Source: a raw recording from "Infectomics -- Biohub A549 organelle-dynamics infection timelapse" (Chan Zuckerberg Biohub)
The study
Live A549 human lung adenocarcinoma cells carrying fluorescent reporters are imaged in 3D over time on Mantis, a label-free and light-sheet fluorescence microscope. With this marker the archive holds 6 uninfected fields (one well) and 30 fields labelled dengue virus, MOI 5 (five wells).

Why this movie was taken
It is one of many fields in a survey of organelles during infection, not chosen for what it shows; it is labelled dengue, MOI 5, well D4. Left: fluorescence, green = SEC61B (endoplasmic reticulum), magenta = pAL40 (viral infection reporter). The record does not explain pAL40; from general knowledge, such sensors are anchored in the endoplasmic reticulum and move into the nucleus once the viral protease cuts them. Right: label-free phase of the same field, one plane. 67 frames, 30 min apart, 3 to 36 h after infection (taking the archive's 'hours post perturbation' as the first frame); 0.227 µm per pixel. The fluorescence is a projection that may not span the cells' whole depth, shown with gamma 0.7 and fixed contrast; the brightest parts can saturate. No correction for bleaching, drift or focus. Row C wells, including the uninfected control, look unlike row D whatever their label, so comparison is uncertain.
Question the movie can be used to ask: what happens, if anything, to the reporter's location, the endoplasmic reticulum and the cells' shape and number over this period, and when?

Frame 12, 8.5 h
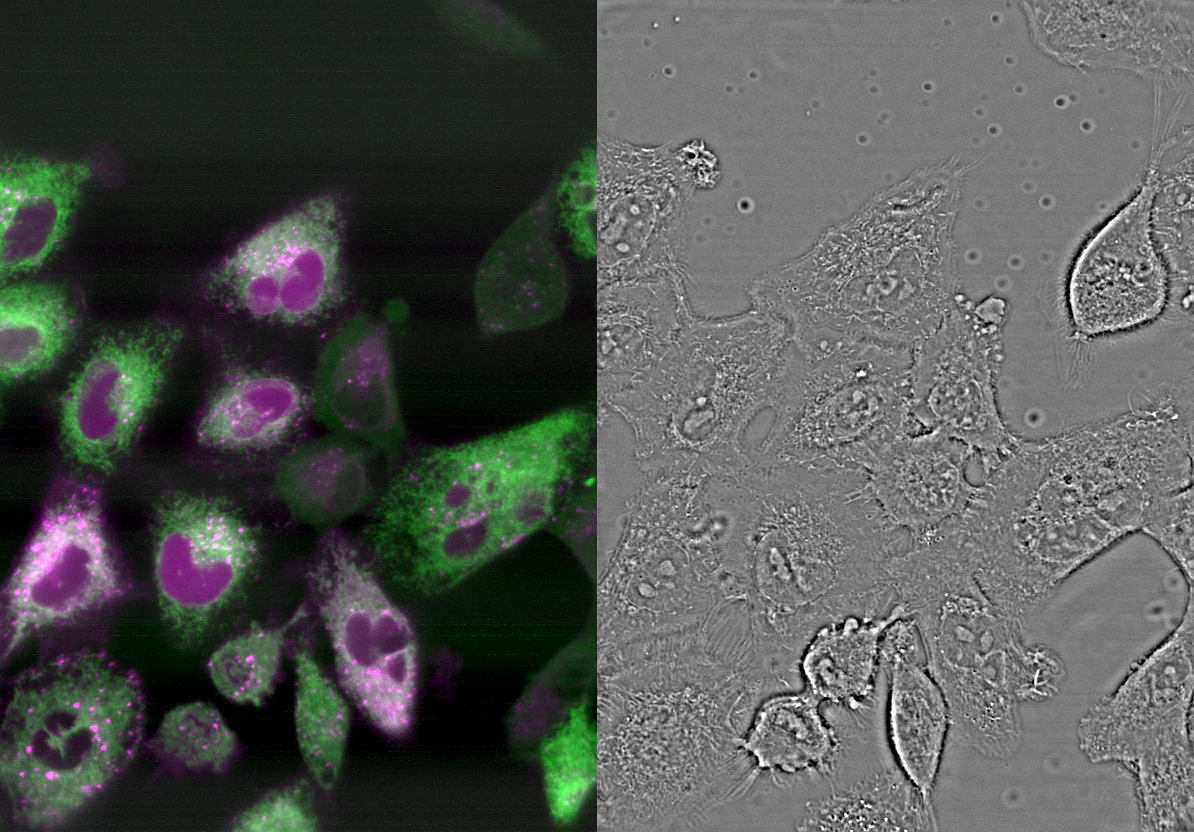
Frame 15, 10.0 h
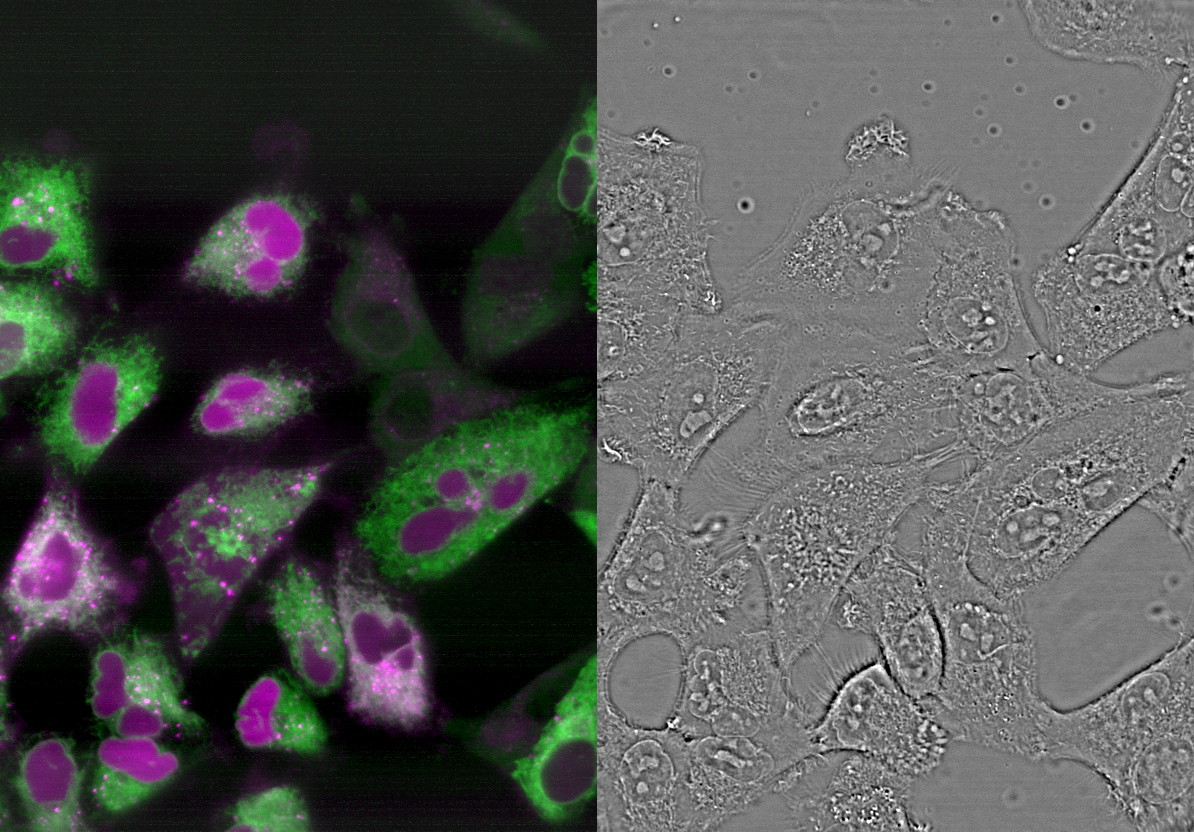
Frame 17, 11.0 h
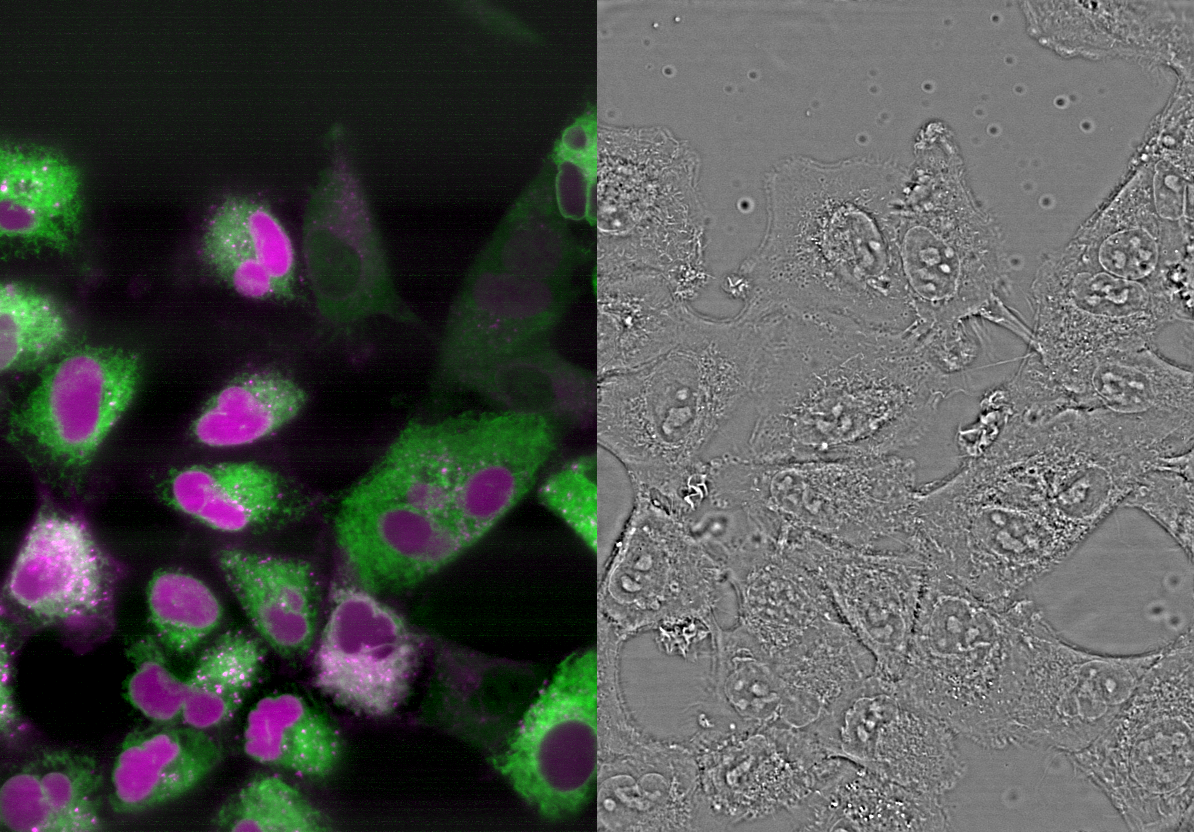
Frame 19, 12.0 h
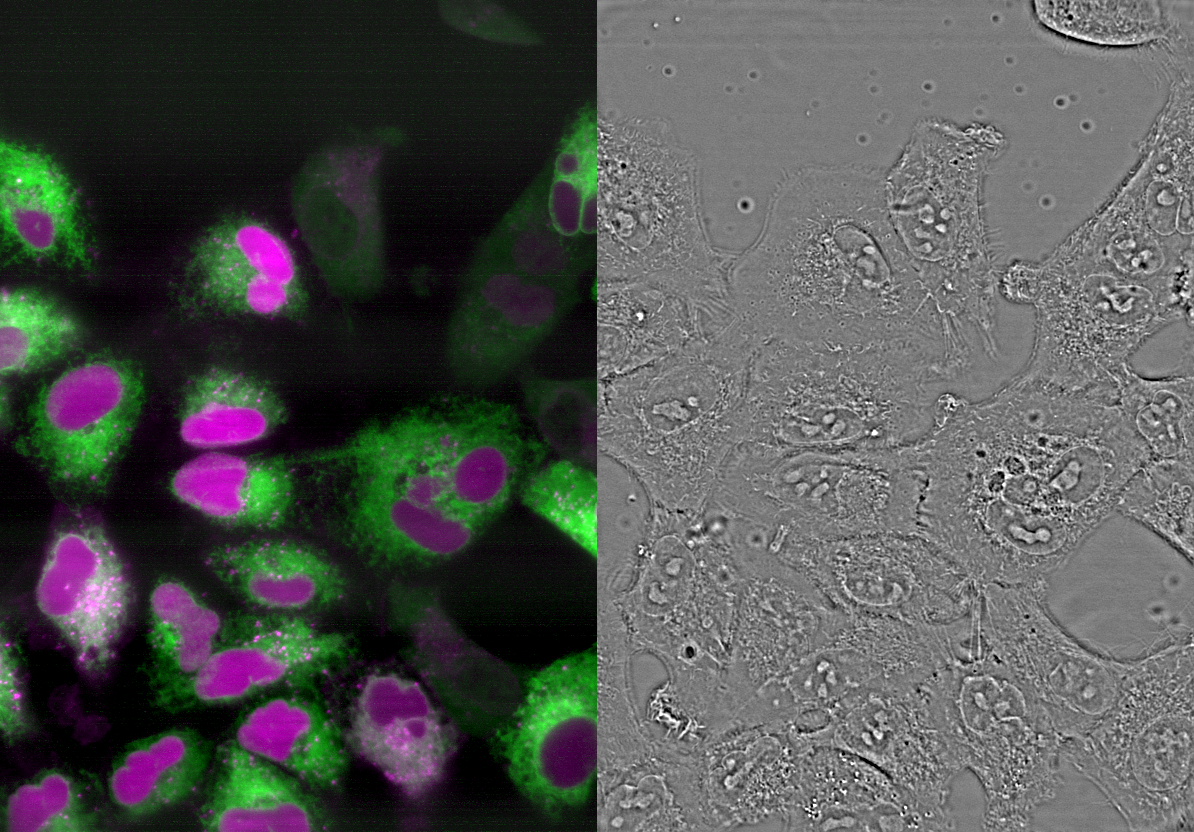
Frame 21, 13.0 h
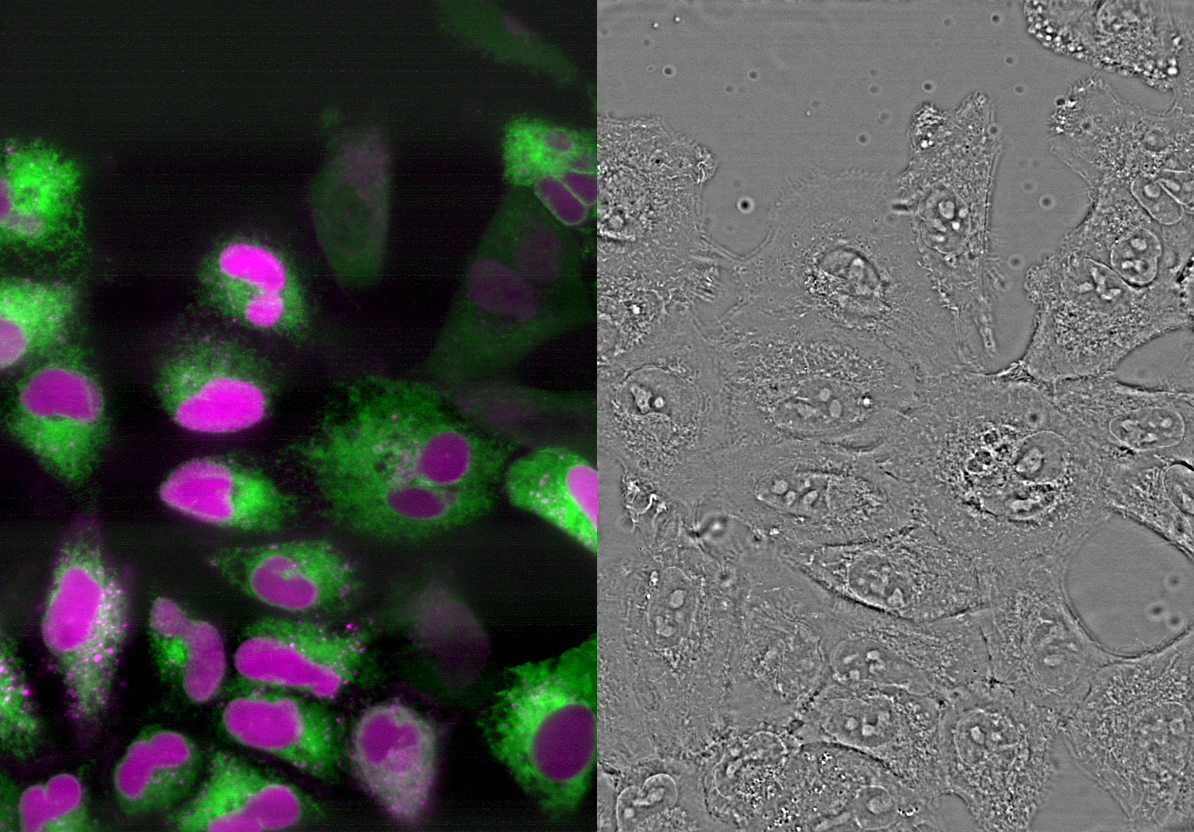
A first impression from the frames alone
Probable sister cells diverge: one fills its nucleus with pAL40, the other never does. Frames: two dim cells respread after a division at 8-8.5 h, both with dark nuclei. The lower one gains a clear pAL40-filled nucleus from 16 to 20 h without dividing again. The upper one keeps an unfilled nucleus to 36 h, survives, and shows neither foam nor blebbing. Inference: sisters should inherit similar leaked reporter and similar expression, so baseline leakage or photodamage cannot easily explain the contrast. One sister may have been infected after birth, received more viral RNA at division, or blocked replication, for example through an earlier interferon response. The lower sister's delay of about 8 h behind most of the field would also fit secondary infection.

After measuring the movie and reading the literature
Two sister cells part ways in dengue culture
In a culture given dengue virus, one cell divided at 8 hours and one daughter switched on the infection sensor about eight hours later while its sister did not by 36 hours, the only one of six sister pairs checked to split this way.

One of six sister pairs checked diverged. In it, a dim A549 cell with an unfilled nucleus divided at 7.5-8 h and left two daughters that respread side by side. The first reader called them probable sisters; tracking shows that they are. The lower one wandered to the right edge, returned, and filled its nucleus with pAL40. The upper one stayed unfilled to 36 h.

Linearised red in the lower nucleus rose from 24-35 at 9.5-14 h to 128 at 18.5 h and a peak of 215. The upper nucleus read 31-58 in every frame, and a patch search free of exact placement never exceeded 92 there after 14.5 h, against 136-223 in its sister. Some early values go the other way: the lower nucleus read 70 at 8.5-9 h, and a patch beside the upper read 192 at 8.5 h, probably from granules.

Could processing make this? The projection may omit depth, so a weak fill above or below could be missed, but a plane missing the upper nucleus is unlikely because the nucleus is clearly outlined through to 36 h. No averaging is involved, every frame is present, and bleaching would not make one nucleus rise. Nuclei in the doubtful well D2 stayed dark.

The cause is untested. Nothing here stains virus or interferon, and that pAL40 is a protease sensor is general knowledge. A published sensor of that design translocates from about 8 h after infection (PMC9640912), and this field brightens at about 8-12 h. Onset at about 16 h would put effective infection near the division, by chance, from leftover virus or an inherited silent genome. Second-round spread, or protection of the upper sister, remains possible.

The other pairs speak against a general rule. Among four whose mother was unfilled at division, two filled in both nuclei (one in D3; one dim D4 pair, weakly, perhaps not fully separated), one D3 pair stayed unfilled in both, and only this one split. Two D4 pairs with already filling mothers both filled. Two touching D3 cells also differ, but their kinship is unknown. D2, C2, C3 and C4 show no filling, so cannot test it.

The record has no paper. Heterogeneous dengue infection is known, and division affects herpes infection in single cells. I found no dengue sister-cell comparison in ten searches of open papers. This is a clean single case, not evidence that division separates infected from uninfected cells.

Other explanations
1) Secondary infection of the lower sister, about 15%: it moved among converted cells, but onset at 15.5-17 h is early for a second round (inference). 2) Upper sister intrinsically protected (interferon, blocked replication), about 12%: it stays unfilled among converted neighbours, and a D3 cell and its two daughters do too, but nothing reports interferon. 3) Upper sister infected but sensor blind, about 5%: its perinuclear pAL40 persists, though a weak response could be missed, since another dim D4 pair fills only weakly (59-115 against 31-58 here). 4) Tracking swap, about 3%: against it, consecutive frames. 5) Leak, photodamage, focus or bleaching: against it, same field and light, dark D2 nuclei, and a signal that rises.

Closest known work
PMC9640912 (opened in passages) is the nearest: ER-anchored dengue protease sensor, translocation from about 8 h, half-maximal at about 14 h, no increase in mock; the passages read say nothing on sisters. PMC5676043 (opened in passages): HSV-1 in single cells; cell-cycle position helps predict infection and 70% of dividing cells show no additional expression after mitosis; the passages read do not compare sisters. What is left as new: one tracked dengue sister pair with opposite reporter outcomes. Not opened, abstract openings only: PMC5826272, extreme heterogeneity in dengue and Zika RNA; PMC6418128, sisters correlated in transcription, no virus; PMC8100109, poliovirus single-cell kinetics.

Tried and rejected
Tracking swap at the field edge: rejected. Hand placement as the cause of 'never fills': rejected by the every-frame patch search. Dimness as a bar to conversion: another dim D4 pair fills, though weakly (red 45 in the mother to 80 and 115 at 18.5 h); its two nuclei may share one cell, since full separation was not shown. Discarded: a whole-field magenta area score, which read 0.05-0.08 in D2 without any filling, and R/G in D2 nuclei, where near-zero green gives ratios up to 139. Several other early D4 divisions were seen but not tracked and are not in the count. The D4 'C' lower nucleus in a check is lumpy and its daughter identity rests on sampled frames.

